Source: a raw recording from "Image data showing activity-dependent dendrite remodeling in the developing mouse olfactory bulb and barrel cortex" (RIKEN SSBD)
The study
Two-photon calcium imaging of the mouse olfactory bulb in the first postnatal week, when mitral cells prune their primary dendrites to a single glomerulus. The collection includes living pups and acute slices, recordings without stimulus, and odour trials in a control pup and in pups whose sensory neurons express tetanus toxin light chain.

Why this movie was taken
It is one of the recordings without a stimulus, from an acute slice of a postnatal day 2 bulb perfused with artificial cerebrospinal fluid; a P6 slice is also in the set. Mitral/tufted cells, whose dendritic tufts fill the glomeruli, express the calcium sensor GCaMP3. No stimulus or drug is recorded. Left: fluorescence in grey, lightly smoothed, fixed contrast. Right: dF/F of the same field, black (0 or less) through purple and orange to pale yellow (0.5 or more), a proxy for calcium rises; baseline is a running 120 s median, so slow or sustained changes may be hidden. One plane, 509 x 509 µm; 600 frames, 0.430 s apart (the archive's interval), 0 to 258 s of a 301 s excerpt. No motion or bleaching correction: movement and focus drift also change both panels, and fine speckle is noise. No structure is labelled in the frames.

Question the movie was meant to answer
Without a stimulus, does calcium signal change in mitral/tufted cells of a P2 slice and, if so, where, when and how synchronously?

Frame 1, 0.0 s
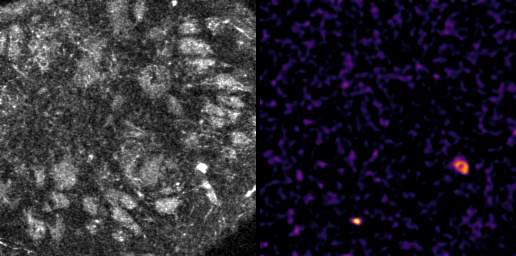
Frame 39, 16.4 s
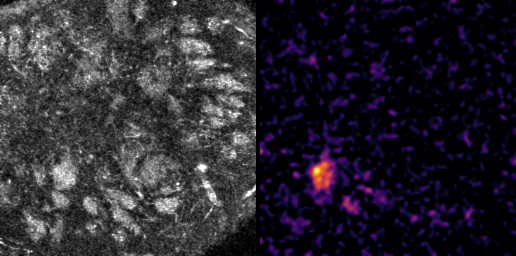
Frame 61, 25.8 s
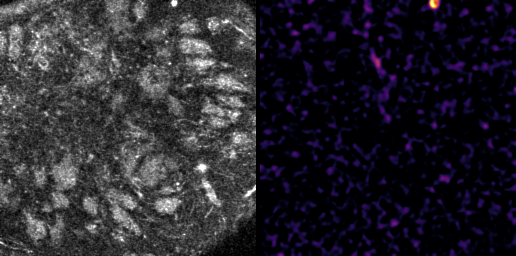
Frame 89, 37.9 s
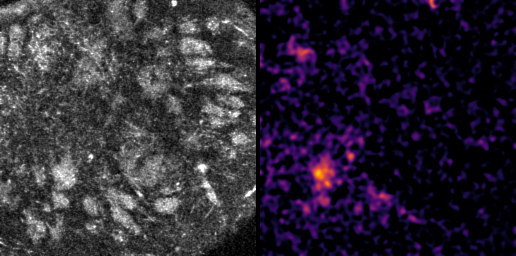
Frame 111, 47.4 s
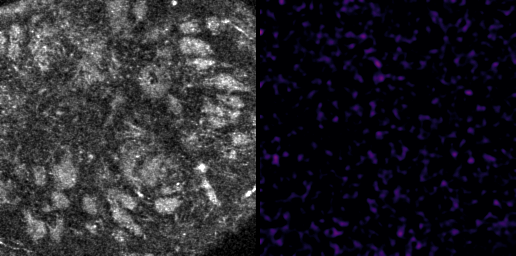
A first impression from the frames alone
One cell body keeps a roughly 31 s calcium rhythm while its neighbours fire about every 9 s. The body is raised at 0 s and rises near 28, 58, 90, 118, 151, 182, 212 and 243 s, each time decaying over several seconds. The spacing is about 29 to 32 s, far more regular than the tuft events (5.6 to 16.4 s). Its slow decay differs from the sub-second tuft bursts. It could be an intrinsically oscillating mitral/tufted cell, a store-driven calcium oscillator, or a damaged, calcium-loaded cell near the cut edge. The ring shape follows from the display maximum in its centre and need not be real structure.

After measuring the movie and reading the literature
Bright bulb cell repeats calcium surge every 31 s
In one newborn mouse olfactory bulb slice, one very bright cell-body-sized structure has a roughly 10-second calcium surge about every 31 seconds, far more regular than any other region measured; its cause and cell type are untested.

What could not be tested comes first: there is no second P2 slice, no drug, no cell identification and no perfusion log, and the source paper could not be read. The cause of this rhythm is therefore unknown.

What is seen is simple. Mitral/tufted tufts in this slice burst for under a second, every 7 to 9 s on median, irregularly. One very bright, soma-sized body, 1 of 98 regions measured, instead begins eight long events about every 30.7 s, with intervals from 28.8 to 31.8 s and a CV of 0.033. When every region is given the same onset rule, this body is the most regular at all four quiet lengths tried; no region in the one P6 slice falls below 0.21. A peak-picker that also counts the bumps within each event gives it CV 0.51, so the regularity is of event onsets.

Projection and averaging are not involved: this is one plane, and the trace averages pixels of one body. The running 120 s median could hide slow change but does not create the events, which appear in the unclipped grey pixels as rises of 50 to 90%. The hole in the dF/F ring is saturation. Only about 300 frames are distinct, so timing is good to about a second, and the period in seconds depends on the archive's interval. The authors chose the excerpt, so persistence outside it is unknown. A bright bar nearby, the field mean and sharpness do not follow the rhythm; image shifts have slight excess power near 31 s but are below 0.05 px.

Is the body alone? Its onsets show no detectable locking to field or two large tuft bursts. Four small spots 171 to 301 µm away peak near 8, 8, 8 and 7 of 8 onsets, against 4.7, 3.7, 5.9 and 4.5 by chance, but 42 of their 105 peaks fall outside the body's windows. With intervals shuffled, one spot survives correction (family-wise p 0.032) and the group count does not (p 0.19). Shared timing is thus a lead, not a result, and no spot or body is shown to lead.

Each event rises in about a second and decays through later bumps, which suggests spike bursts more than a smooth store release; this is inference. High resting brightness near the margin allows a stressed cell, though it recovers after every event.

The nearest paper opened, PMC7244196, describes infra-slow bursting of accessory bulb mitral cells with shorter periods. What is left as new is one P2 body at about 31 s. A longer recording of several P2 slices with synaptic blockers is the next step.

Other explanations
Answers to different questions; they overlap.
1. Cell-autonomous membrane pacemaker: for, interval CV 0.033 and no detectable locking to large bursts; against, possible co-timed spots. About 0.4.
2. Entrained member of a sparse group: for, (58,216) and weaker spots; against, the group count fails its null and spots fire often outside the events. About 0.3.
3. Stressed or calcium-loaded cell near the cut edge: for, very high resting brightness and position; against, full return after each event for 258 s. About 0.3 as cell state; compatible with 1, 2 or 4.
4. Internal-store oscillator: period fits; fast rise and later bumps fit bursts at least as well; untested. About 0.2.
5. Common external pulse (perfusion, laser): no logs; slight excess of image-shift power at 28-35 s, but bar and field unchanged. About 0.05.
6. Motion, focus, clipping or display scaling as cause: below 0.03; clipping explains the ring hole only.
7. Chance co-timing of the spots: about 0.5 for the three weaker spots.

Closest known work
Nearest: PMC7244196 (opened by passages). Accessory bulb mitral cells fire infra-slow periodic bursts, intrinsic or entrained, in synchronized groups; burst frequency about 0.06 Hz, burst 6-9 s, interburst about 10 s; also in young mice (figure caption: as young as P8). Same: periodic multi-second bursts. Differs: accessory bulb, period about half, identified cells, older. Left as new: one P2 body at about 31 s in a slice whose bulb region is not labelled, so accessory bulb is not strictly excluded.
PMC11873734 (opened): same lab's P1-2 waves; no such rhythm in passages read.
PMC4294165 (opened by passages): sustained firing in accessory mitral cells; possible mechanism only.
PMC10644373 (opened by passages): same pruning system, no matching activity.
PMC11275187, PMC8982644 (not opened; abstract openings): mitral cell bursting in slices.

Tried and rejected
Motion, focus, field brightness, local background and bright bar as causes. Clipping as cause of rises. Locking to field or two large tuft bursts: none detected. Response to field bursts between events: none visible, only 5 qualifying bursts. A second equally regular region: none of 98 in P2 or P6. Region (118,62), power near 31 s: two early slow humps, r 0.01 with the body.
Claim narrowed: checks used circular shifts and favoured four co-timed spots (0 of 189 shifts). A periodic trace offers few independent phases, and at every single-frame shift 1 did reach the observed r 0.42. The interval-shuffle test, fairer, supports one spot. A fifth region (24,164) scored z 2.95 there but was not prominent in the correlation test. Mean autocorrelation of the four spots (0.47) is not independent evidence because they were chosen by correlation. 16 regions had z below -2, fewer events in the windows than shuffled; unexplained, and the shuffle test may be imperfectly calibrated.

